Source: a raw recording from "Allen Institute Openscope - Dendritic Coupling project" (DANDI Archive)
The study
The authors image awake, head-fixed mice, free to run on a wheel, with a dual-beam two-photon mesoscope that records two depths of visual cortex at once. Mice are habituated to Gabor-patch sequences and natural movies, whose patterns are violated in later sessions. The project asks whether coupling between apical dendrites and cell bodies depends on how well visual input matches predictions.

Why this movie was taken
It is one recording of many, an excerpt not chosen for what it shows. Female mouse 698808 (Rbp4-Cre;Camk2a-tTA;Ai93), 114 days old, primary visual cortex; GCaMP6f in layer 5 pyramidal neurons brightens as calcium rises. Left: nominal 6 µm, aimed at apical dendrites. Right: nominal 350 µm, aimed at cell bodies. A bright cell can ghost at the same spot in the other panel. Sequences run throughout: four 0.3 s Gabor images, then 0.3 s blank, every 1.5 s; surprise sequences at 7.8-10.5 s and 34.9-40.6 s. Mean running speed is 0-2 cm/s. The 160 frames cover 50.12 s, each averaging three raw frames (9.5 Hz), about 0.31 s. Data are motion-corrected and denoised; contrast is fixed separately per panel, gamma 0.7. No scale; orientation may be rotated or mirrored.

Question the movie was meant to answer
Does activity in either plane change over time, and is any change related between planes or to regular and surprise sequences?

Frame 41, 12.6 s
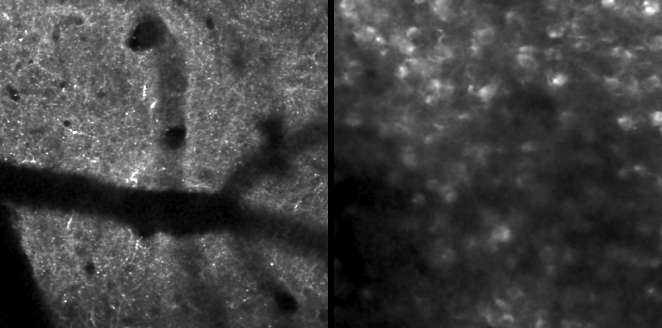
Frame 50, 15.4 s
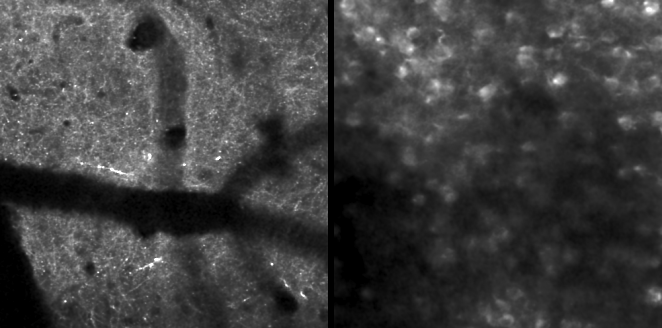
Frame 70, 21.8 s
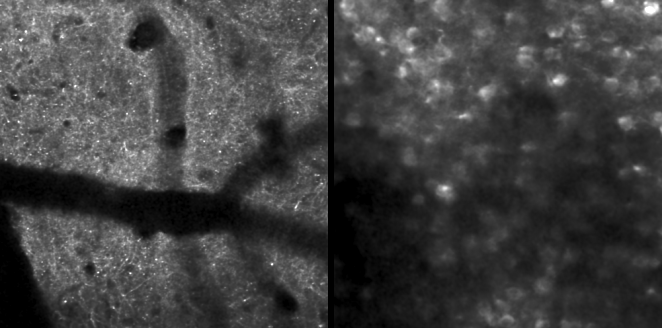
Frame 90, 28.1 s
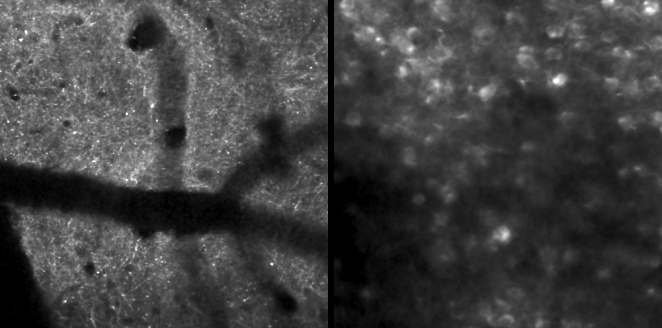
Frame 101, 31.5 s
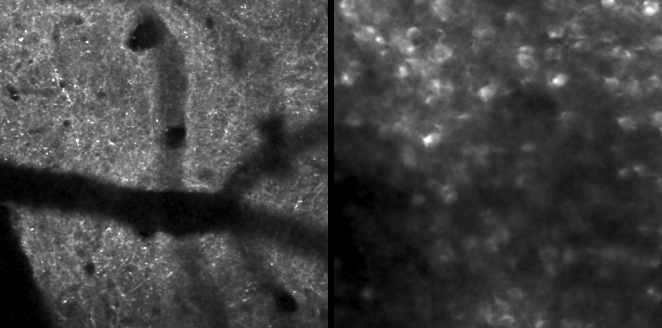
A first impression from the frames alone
One soma fires at nearly the same point of the sequence four times, hidden by the population average. Frames: this soma flares at about 12.6, 27.7, 42.9 and 45.7 s. Inference: the surprise windows last 2.7 and 5.7 s, which fits two and four 1.5 s sequences without the final blank, so sequence starts can be extrapolated from 7.8 and 34.9 s. On that clock all four flares begin about 0.3-0.45 s after a sequence start, near the first or second image. The first three are also about ten sequences apart. The notes found no rhythm in overall activity, but cells tuned to different images would cancel in an average. Visual cortex cells are known to be orientation- and image-selective and to respond only on some trials. The phase was noticed after the fact among many cells, so chance is a real alternative.

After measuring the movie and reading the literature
One cell fires at the same sequence moment
A layer 5 cell in mouse visual cortex skips most repeats of a 1.5-second picture sequence, but all four of its clear flares start about 0.3-0.5 s into the sequence, and the matched cell also keeps to one narrow moment (mostly 0.4-0.8 s) in a recording four days later; ordinary picture-driven firing is the likely reason, though that cause was not tested.

What cannot be tested comes first: there is no stimulus table or image identity, and only 50 s of an hour. The timing is seen; its cause is inferred.

A layer 5 cell body in the dim part of the deep plane flares clearly four times, separately from the brighter soma it touches. Onsets fitted through the 0.315 s frames are 12.79, 27.78, 42.81 and 45.66 s. On a sequence clock rebuilt from the surprise times, 4 of 4 begin 0.29-0.45 s into the sequence, for every period the listed times allow (R=0.92-0.97). The observation is correct.

Alone it is weak. The chance probability is 0.006, or 0.064 after allowing for 11 candidate cells; a very loose threshold adds four small events, one well off phase; and a 2.49 s period folds the trace slightly better. The useful test is an independent session. Four days later the matched cell put 6 of 6 events over 0.05 dF/F at 0.48-0.68 s (p=0.0002 uniform, 0.0009 against other cells' phases). Looser thresholds give 13 of 14, with one at 1.49 s, but an intermediate one weakens it to 7 of 8, p=0.006. Session 745 has too few events.

Other cells do the same. With three or more events, 23 of 49 cells lock individually in the three fixed-block movies, 5 of 19 in the two rotate movies and 0 of 12 in one natural-movie control. Most cells do not lock individually in this mouse. Different cells prefer different moments, so cancellation in the average is plausible in this movie, where pooled events are not locked and the plane mean is borderline; in the other four Gabor movies the mean does lock.

The ten-sequence rhythm is not supported: a fourth flare follows within two sequences, and 2 of 25 other cells have that spacing against 2.7 expected. The test would miss a rhythm in only two cells. The matched cell also fires in a blank while the mouse runs, so not all its activity is visual.

Frame averaging and denoising blur the onsets but do not create a shared phase; the control was processed alike. The simplest account, about 80% likely, is a sparse response to one of the first two images. Nearest in print is the predecessor dataset, whose caption describes single cells aligned to each Gabor sequence (PMC10192216); element- and time-selective V1 cells are also known (PMC10849505). What remains new is one cell's timing in two short excerpts: real, but ordinary.

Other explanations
1. Chance phase coincidence, chosen after the fact. For: n=4, selection-corrected p=0.064. Against: locked again in 809, the one session with enough events. About 9%.
2. Spontaneous or state-driven bursts. For: fires in the blank while running (745). Against: predicts no fixed phase; mean running is 0-2 cm/s in main and 0 in 809. About 5% as the whole account; probably adds some events.
3. Position or elapsed-time signal independent of image. Not separable without stimulus identities. About 4%.
4. Artefact (ghost, bleed, motion, averaging). Against: distinct soma, phases unchanged by neighbour and neuropil correction. About 1%.
5. Ten-sequence recurrence. For: three onsets about 15.0 s apart. Against: fourth flare 1.9 sequences later; 2 of 25 cells against 2.7 expected; blind to only 2 cells. About 1%.
6. Surprise response. Against: none of 4 flares in a surprise window (little power: 6 of about 33 sequences); in 809 2 of 6 events are inside, 4 outside. Under 1%.

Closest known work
PMC10192216 (opened in passages; nearest): same style of stimulus (four 0.3 s Gabor images, 0.3 s grey), L2/3 and L5 somata and dendrites, single ROIs aligned to each sequence. Differs: earlier dataset, other mice, Gabor locations redrawn each session. Left as new: only this one cell's timing in two short excerpts.
PMC10849505 (opened in passages): V1 L2/3 cells selective for elements of ABCD grating sequences, with preferred times ('time fields'). Differs: superficial layers, gratings, hundreds of repeats.
PMC10860604 (opened in passages): population averages and per-ROI U-versus-D selectivity across days; no event-phase analysis in the passages read.
PMC8397766 (opened in passages): V1 grating responses stable across sessions, skewed reliability. Differs: gratings and movies, full sessions.
PMC7018721 (search opening only, not opened): sparse, variable V1 responses to natural images.

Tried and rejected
Saturation, ghosting, neighbour bleed, duplicate frames, clock period: none explains the locking. The ghost in the left panel at this spot is about 10% or less at the first two flares.
Ten-sequence recurrence: none found, with injection control.
Processing: three-frame averaging and temporal denoising blur onsets and can lift the frame before a flare (frame 136), biasing onsets slightly early; they cannot create a common phase, since the frame interval (0.315 s) does not divide 1.5 s evenly and the control shows no peak. Shrinking and gamma leave timing intact. Excerpting can flatter: this 50 s was not chosen for content but the cell was chosen for its phase; 809 is the guard.
Missed by my automatic detector: the target is absent from the main-movie cell list (it kept only the neighbour), so it was measured by hand-placed ROI; the matched 809 cell was found automatically.
Not testable: neighbour cell A (1-3 fitted events per movie).

